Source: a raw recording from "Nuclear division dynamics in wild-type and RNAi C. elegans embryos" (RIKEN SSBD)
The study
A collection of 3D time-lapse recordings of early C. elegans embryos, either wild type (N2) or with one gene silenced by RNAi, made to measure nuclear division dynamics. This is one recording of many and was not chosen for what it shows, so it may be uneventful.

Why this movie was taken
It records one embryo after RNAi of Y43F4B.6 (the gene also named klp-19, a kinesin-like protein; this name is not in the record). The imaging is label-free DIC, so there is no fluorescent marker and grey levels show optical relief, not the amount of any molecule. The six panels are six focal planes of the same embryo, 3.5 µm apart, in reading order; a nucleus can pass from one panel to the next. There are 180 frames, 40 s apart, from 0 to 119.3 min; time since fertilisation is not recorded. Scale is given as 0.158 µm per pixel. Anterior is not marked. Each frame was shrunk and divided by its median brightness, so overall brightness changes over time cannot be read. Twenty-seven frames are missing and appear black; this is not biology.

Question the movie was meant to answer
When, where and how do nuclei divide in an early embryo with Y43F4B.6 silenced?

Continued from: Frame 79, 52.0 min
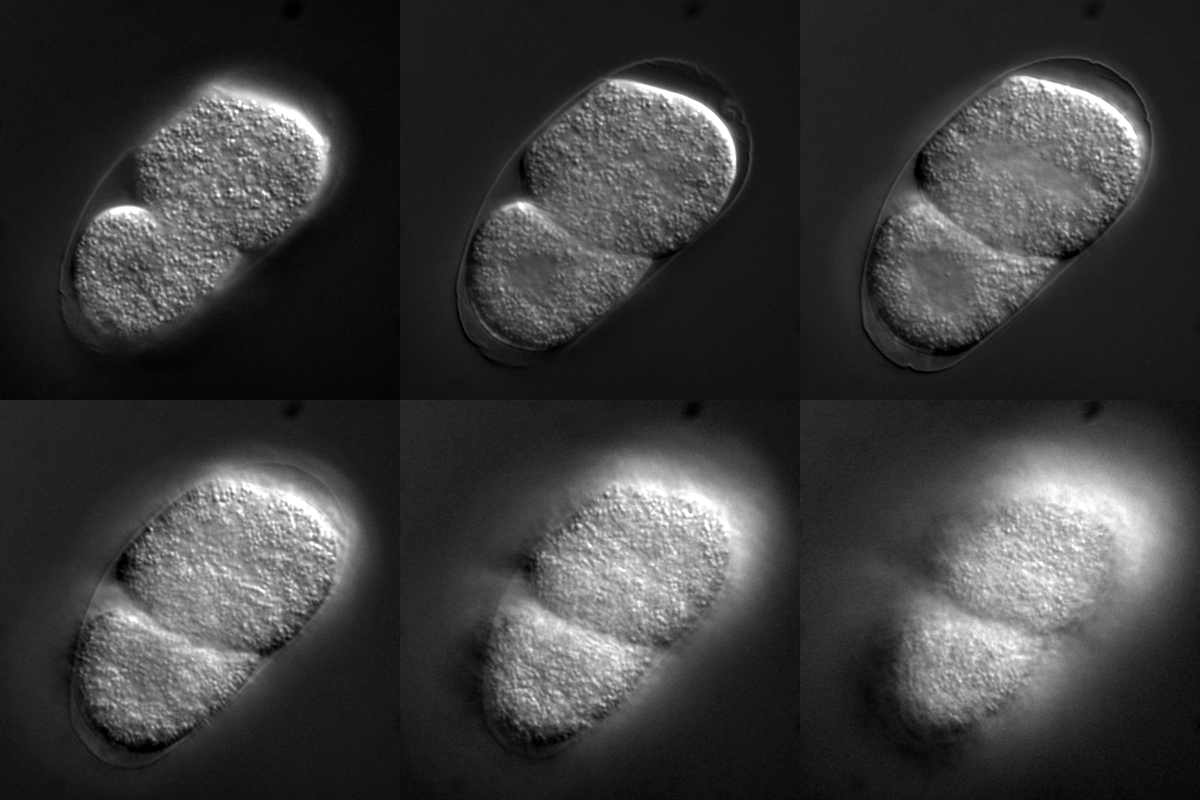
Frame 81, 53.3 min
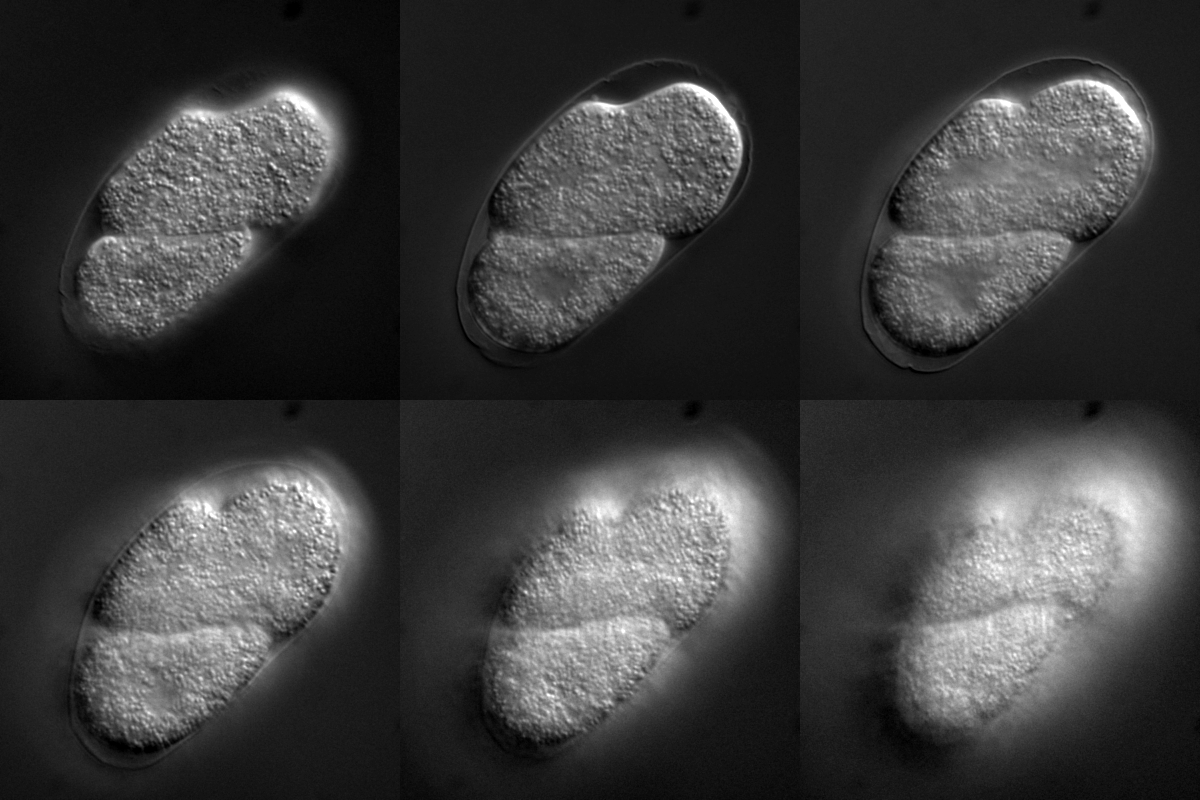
AB has begun cytokinesis while its elongated spindle skews toward the embryo's long axis. The long clearing turns by roughly 20–25° from its nearly crosswise position at 52.0 min, and AB lengthens with it. One end of AB presses back along a flank and fills the gap there beside P1, while the other end rounds up toward the anterior. P1 is reshaped in turn: its shoulder flattens and the shared boundary swings and straightens. Probably the lengthening spindle is confined by the eggshell. In wild type, this skew makes the rear daughter ABp and marks the dorsal side.

A furrow cuts into AB's free surface in nearly every plane, roughly over the middle of the clearing, with none yet on the side touching P1. This lopsided ingression probably reflects a stronger contractile ring on the free cortex. It comes about 20 min after the zygote's furrow, against 13–15 min in wild-type embryos recorded the same way, so this two-cell stage is unusually long.

P1's long clearing has become smaller and irregular, so its nuclear envelope is probably breaking down, after AB's. Lagging chromatin cannot be resolved here.

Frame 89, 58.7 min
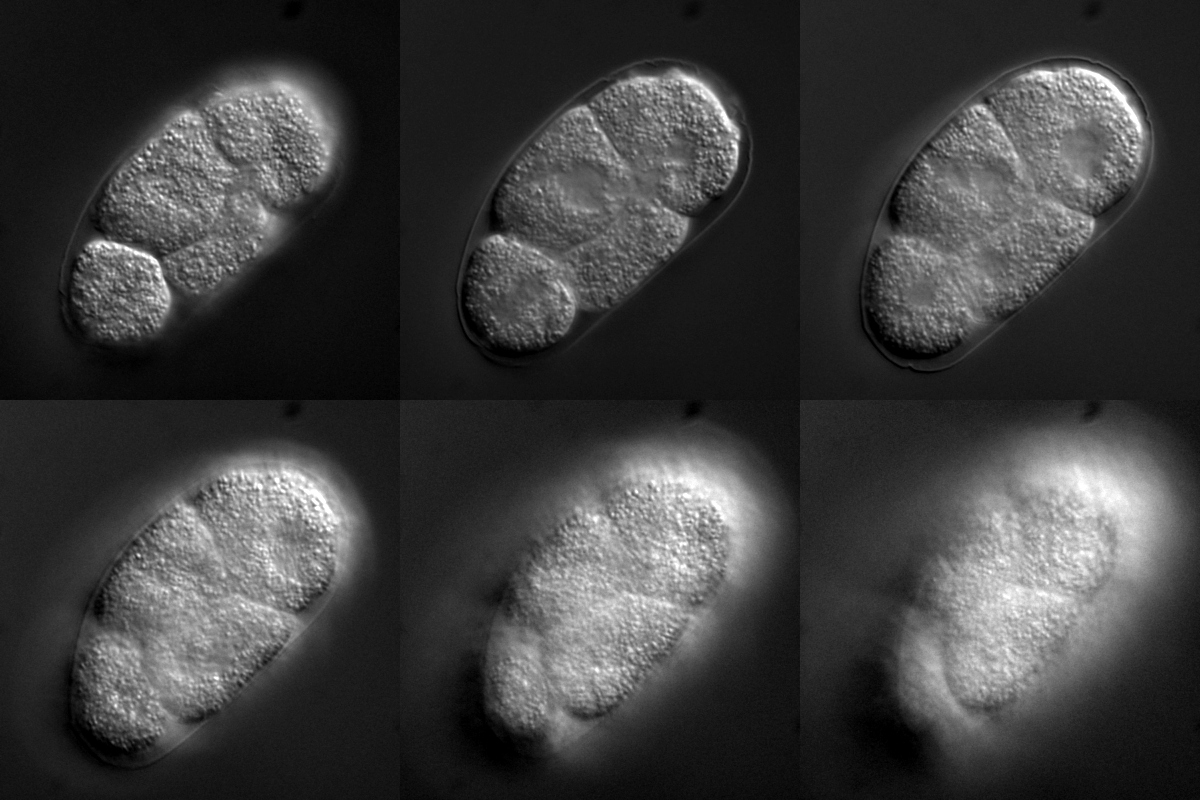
The embryo has reached four cells, with AB dividing first and P1 about 3 min behind. AB's furrow crosses most of the cell by 54.0 min, and a boundary separates ABa from ABp by 55.3 min. P1 then shows a long clearing, probably its anaphase spindle, lying along the anterior–posterior axis, unlike AB's. P1 elongates through 56.0 min, pushing one end forward against ABa, and by 56.7 min a furrow sets off a rounded, smaller posterior P2 from EMS. In wild type, P1's centrosome pair rotates to give this axis. The resulting diamond arrangement, with ABp and EMS on opposite flanks, looks normal.

ABa's small clearing at 57.3 min is drawn out toward ABp rather than round; by 58.7 min ABa has a broad disc, probably its re-formed nucleus, while ABp's clearing is still irregular and a clear strand runs from it toward the ABa boundary. EMS also has a diffuse clearing near P2. In a wild-type embryo at this stage, both AB daughters already have rounder nuclei. With P1's nucleus already split in the previous cycle, lagging or bridged chromatin is a reasonable explanation, but a spindle remnant or nuclei still reassembling beside centrosomes could look similar.

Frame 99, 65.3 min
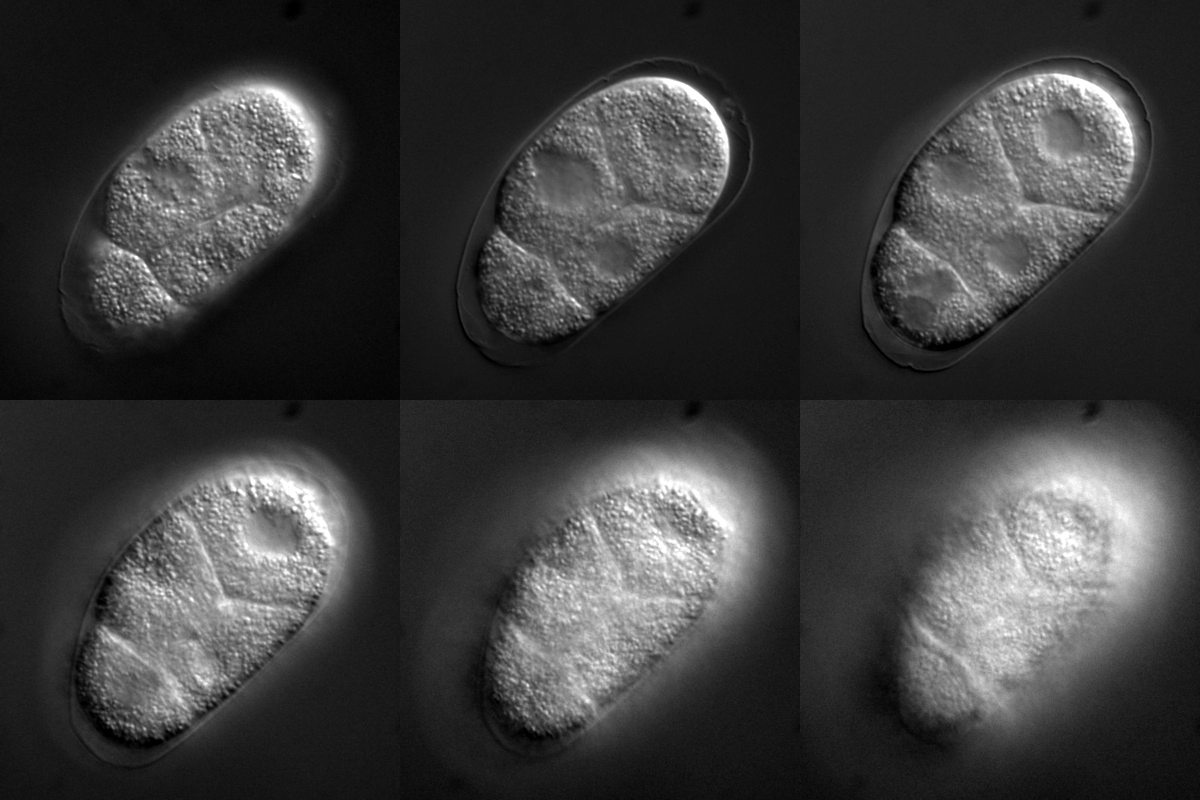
The four cells have rebuilt nuclei and entered an interphase or early-prophase pause, but P2 again carries a divided nucleus. At 63.3–65.3 min P2 shows two adjoining smooth discs in the middle plane, one toward its anterior boundary and one behind, repeating what its mother P1 showed. ABp's nucleus also begins unevenly: at 60.7–61.3 min a smaller disc lies beside the larger one, and a single broad disc remains by about 63.3 min. In wild-type four-cell embryos recorded the same way, each cell has one round nucleus. Recurrence in a second division favours faulty chromosome segregation, the reported effect of KLP-19 loss (PMC10634869), over a one-time failure of the parental genomes to merge. ABp's smaller disc, however, could be a centrosome region. ABa's nucleus swells and spreads into a deeper plane, and EMS's sharpens at 62.0–63.3 min.

The cells press together meanwhile. P2 and the AB daughters are rounded with deep notches at 58.7 min; by 63.3–65.3 min the notches have filled, P2 has flattened against its neighbours, and the boundaries are straight and crisp. Relaxing post-mitotic cortex plus cadherin-type adhesion probably drives this. In other work, P2 signals to ABp through Notch and to EMS through Wnt across such contacts. No nucleus has clearly broken down.

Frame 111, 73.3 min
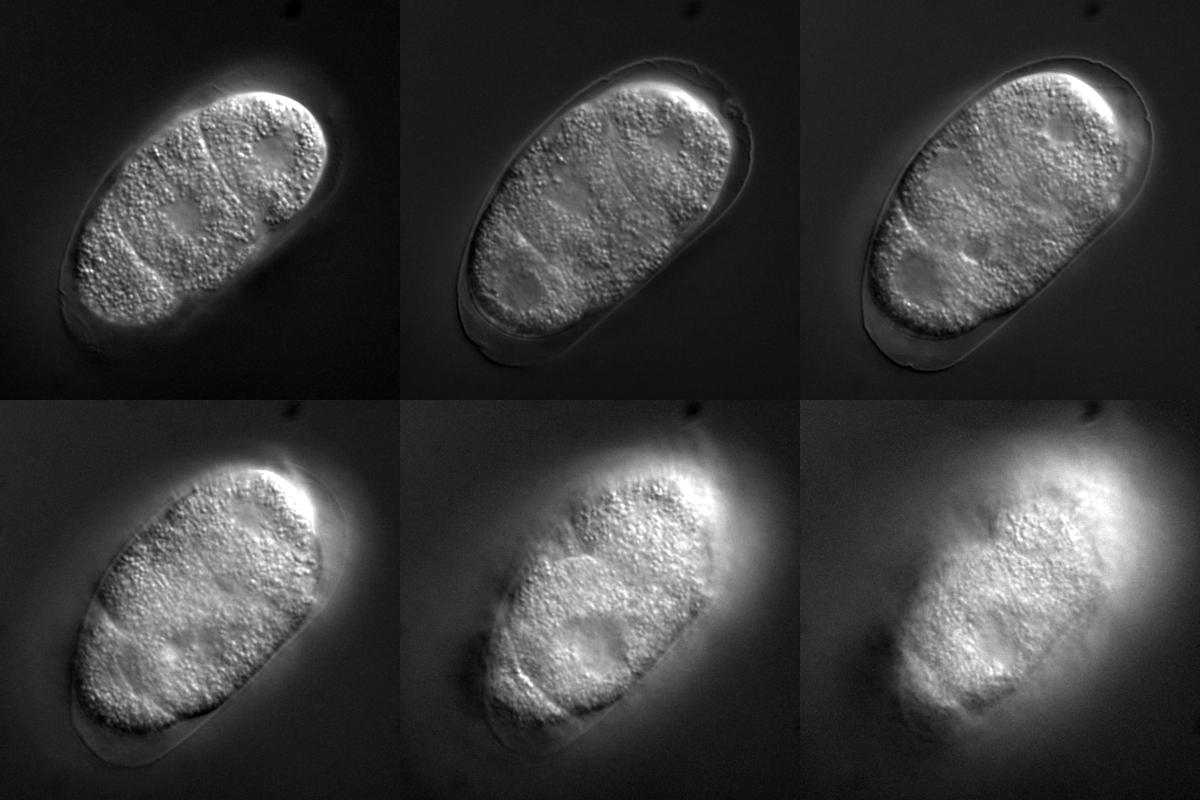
The AB daughters have probably entered mitosis almost together, and the embryo has rolled about its long axis inside the eggshell. ABa and ABp keep large nuclei through 69.3 min; the rims soften by 70.6 min, and by 73.3 min smaller, indistinct clearings at different depths replace them. These are probably spindle poles or separating chromatin regions, though no finished furrow is resolved.

Between 70.6 and 73.3 min, ABa and ABp come to span the uppermost plane, while EMS's broad nucleus drops from the middle planes to the deep ones. P2's nucleus and the eggshell rim keep their depth, so refocusing cannot explain this. In wild type, AB-daughter spindles form roughly left–right; lengthening in a confined shell probably drives the roll here.

EMS's nucleus shifts toward its free flank from 68.0 min. P2's two discs give way to one round disc by 68.7 min, as P1's did shortly before its mitosis, so the compartments have probably come together as they swelled. ABa's nucleus also looks double in one plane at 67.3 min but single just below. EMS and P2 still look intact, preserving the normal AB-first order.

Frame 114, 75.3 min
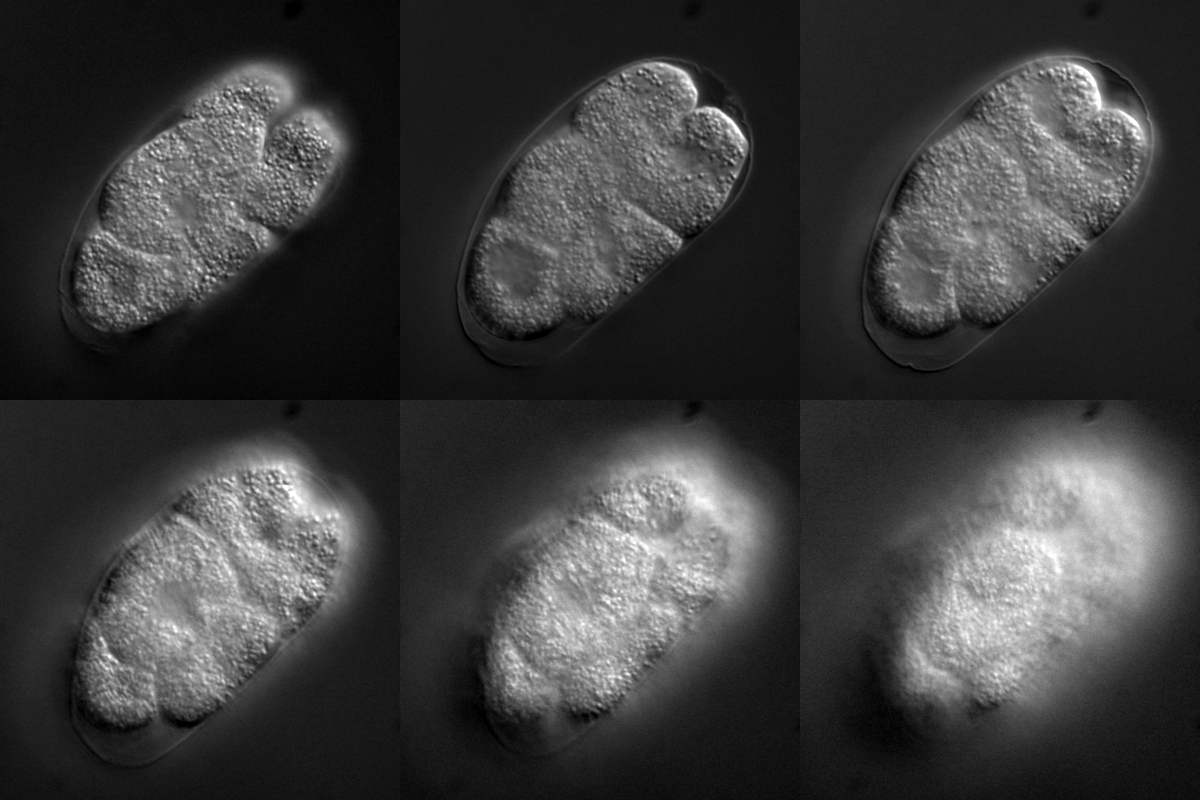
ABa is now in cytokinesis, so the small clearings at 73.3 min probably belonged to cells already in anaphase. By 74.0 min, within 40 s, a deep notch cuts ABa's anterior surface in most planes, and its two halves bulge forward into the space at the anterior eggshell. By 75.3 min the cleft has narrowed between two rounded lobes, presumably the future ABal and ABar. As in AB, the ring cuts the free cortex first.

ABp has probably divided or nearly so. It is notched on both flanks at 74.0 min, and at 75.3 min part of it, with an oblong clearing, reaches back alongside P2, separated from it by a cleft in deeper planes. No complete boundary between its daughters is resolved.

EMS's disc moves toward mid-embryo by 74.0 min, probably pushed by its dividing neighbours, then becomes an indistinct clearing by 75.3 min, perhaps at envelope breakdown. P2's nucleus remains intact, so the order is still normal. Furrowing appears robust, but it does not test chromosome segregation after klp-19 RNAi.

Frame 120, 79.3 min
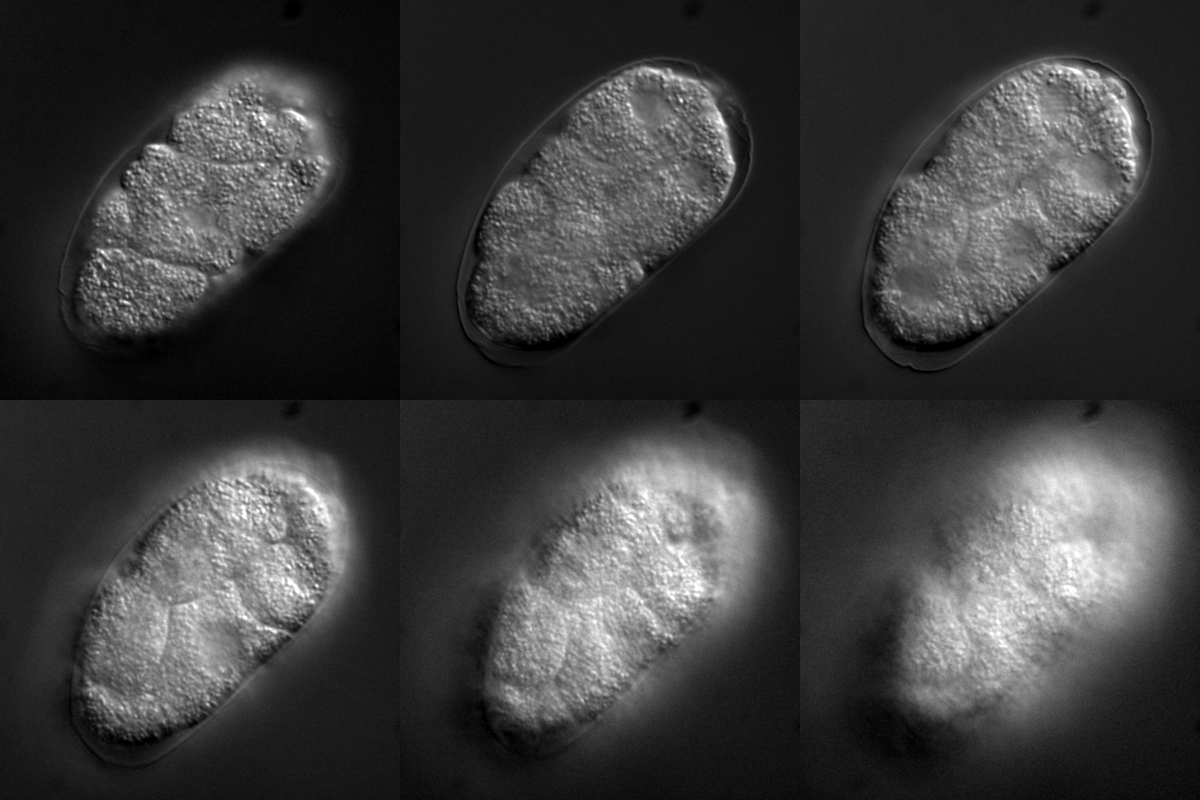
EMS has now entered cytokinesis, following the AB daughters and ahead of P2, as in wild type. Its clearing lengthens along the anterior–posterior axis by 77.3–78.6 min, probably around an anaphase spindle. By 79.3 min its free flank is notched in several planes, and a curved boundary outlines a posterior cell beside P2. These are probably the future MS and E, though no complete partition is resolved. In other work, Wnt signalling from P2 orients this spindle and specifies E.

ABa's daughters press together as the cleft between them fills by 78.6 min, and the cleft beside P2 closes by 77.3 min, probably through cortical relaxation and adhesion. Round clearings in the anterior cells suggest nuclei are re-forming there.

P2's disc is sharp at 76.0 min but indistinct by 79.3 min, perhaps because its envelope is breaking down. The order of division remains normal, but the pace is slow: AB and ABa furrowed about 21 min apart, against about 16 min in a wild-type embryo recorded the same way. Subtle klp-19 segregation errors could still be hidden.

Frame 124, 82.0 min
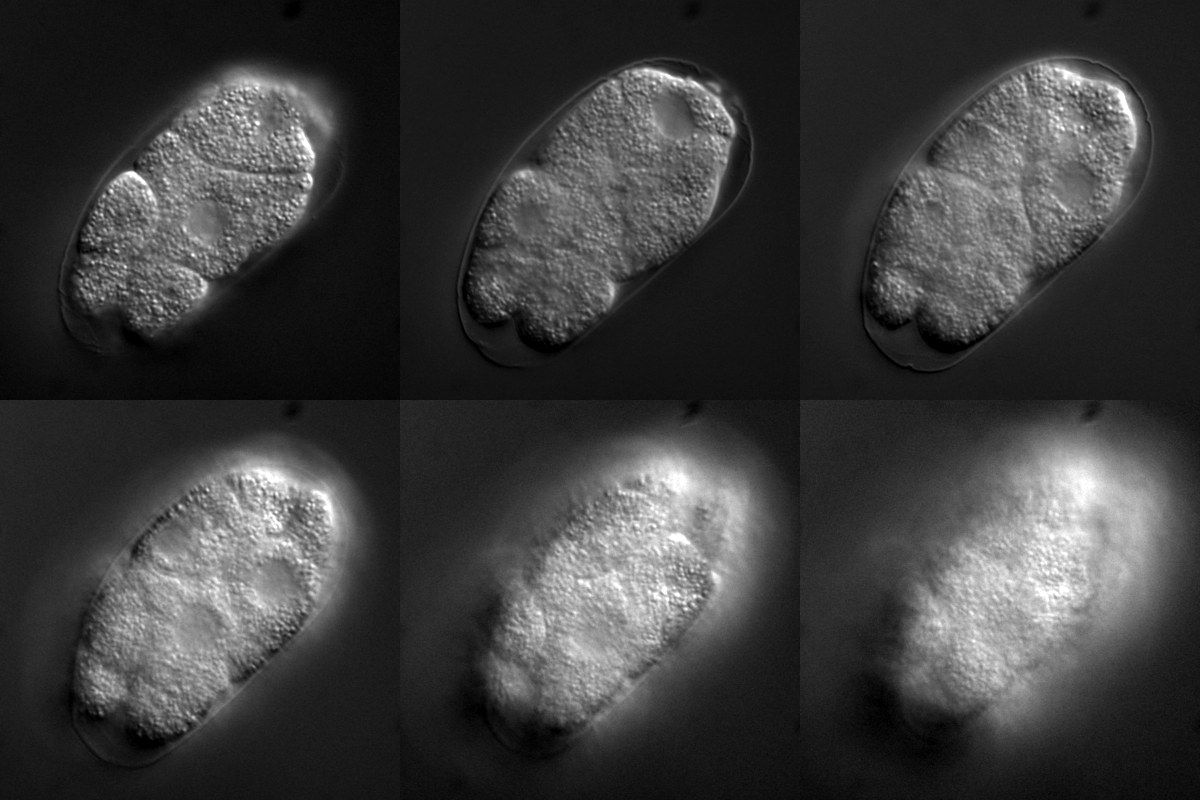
P2 is now dividing, the last of the four cells to do so, which brings the embryo close to eight cells. P2's posterior surface dents slightly by 81.3 min and is deeply cleft in the three upper planes by 82.0 min, about 2–3 min after EMS began to furrow. A small lobe lies beside the presumed E cell and a larger one toward ABp's descendants. These are probably the future P3 and C, so P2's unequal division appears preserved, although a full partition is not resolved.

EMS completes most of its division meanwhile. Its flank notch deepens through 80.6–81.3 min, and E bulges upward as a rounded cell with a re-forming nucleus by 82.0 min.

The presumed four AB granddaughters each show a fairly round nucleus at a different depth, expanding as they enter interphase. No split nucleus like those in P1 and P2 is resolved among them, so in these cells the chromosomes probably regrouped into one nucleus. Incomplete RNAi could explain such a mild outcome, and small segregation errors remain possible.

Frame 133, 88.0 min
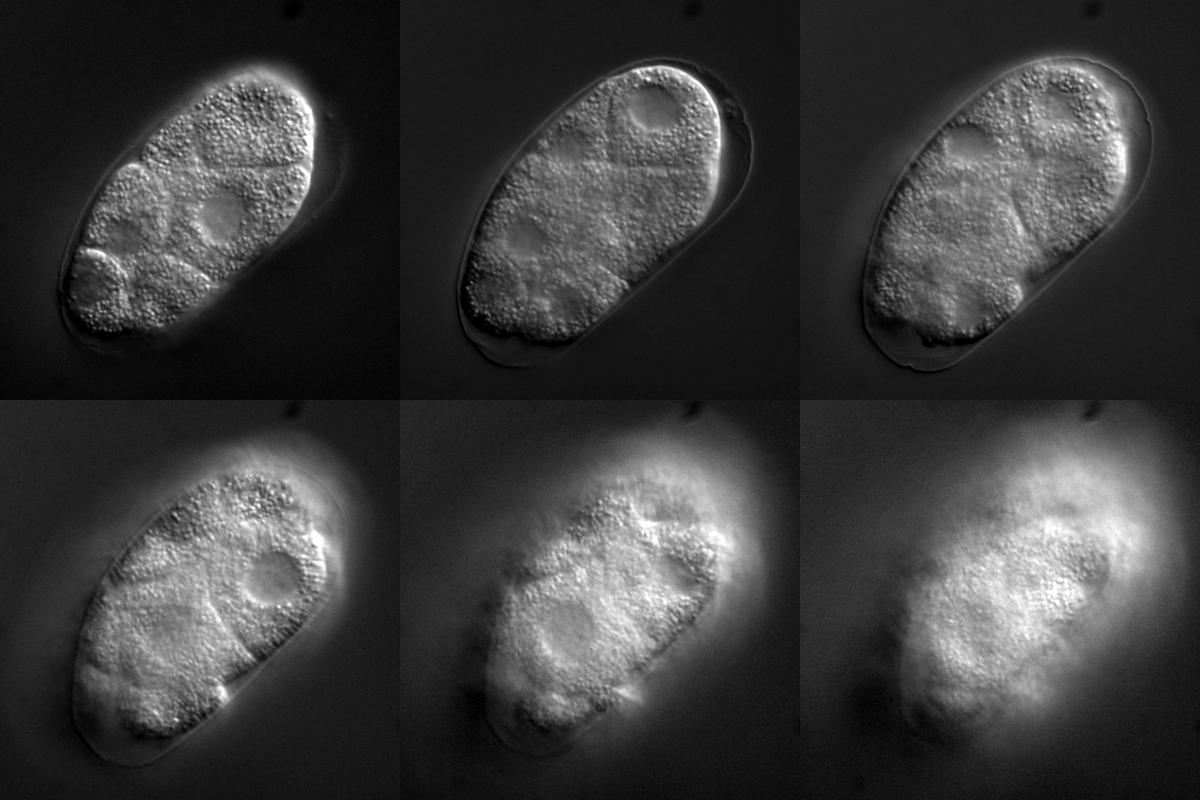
The embryo has completed its third round of divisions and entered an eight-cell interphase. By 84.0 min a crisp curved boundary encloses the small P3 against E, with the larger C beside it, so P2's unequal division succeeded. In other work, P2 reverses its polarity so that P3 is born touching E, as here. P3 bulges up as a rounded cell, and the posterior cleft between it and C shallows from about 86 min and is almost gone by 88.0 min, probably as the cortex relaxes and adhesion spreads the contacts. E also flattens against its neighbours.

The presumed AB granddaughters' nuclei enlarge and become sharply round, including one deep in the posterior half, probably through continued import before their next mitosis. P3 has a small nucleus by about 86 min; C's remains indistinct. No rim has clearly broken down. Each nucleus that can be followed looks single, unlike the divided nuclei of P1 and P2 in the two preceding cycles. The visible defect is therefore not getting worse, though RNAi efficiency is unknown and small chromosome losses would be invisible.

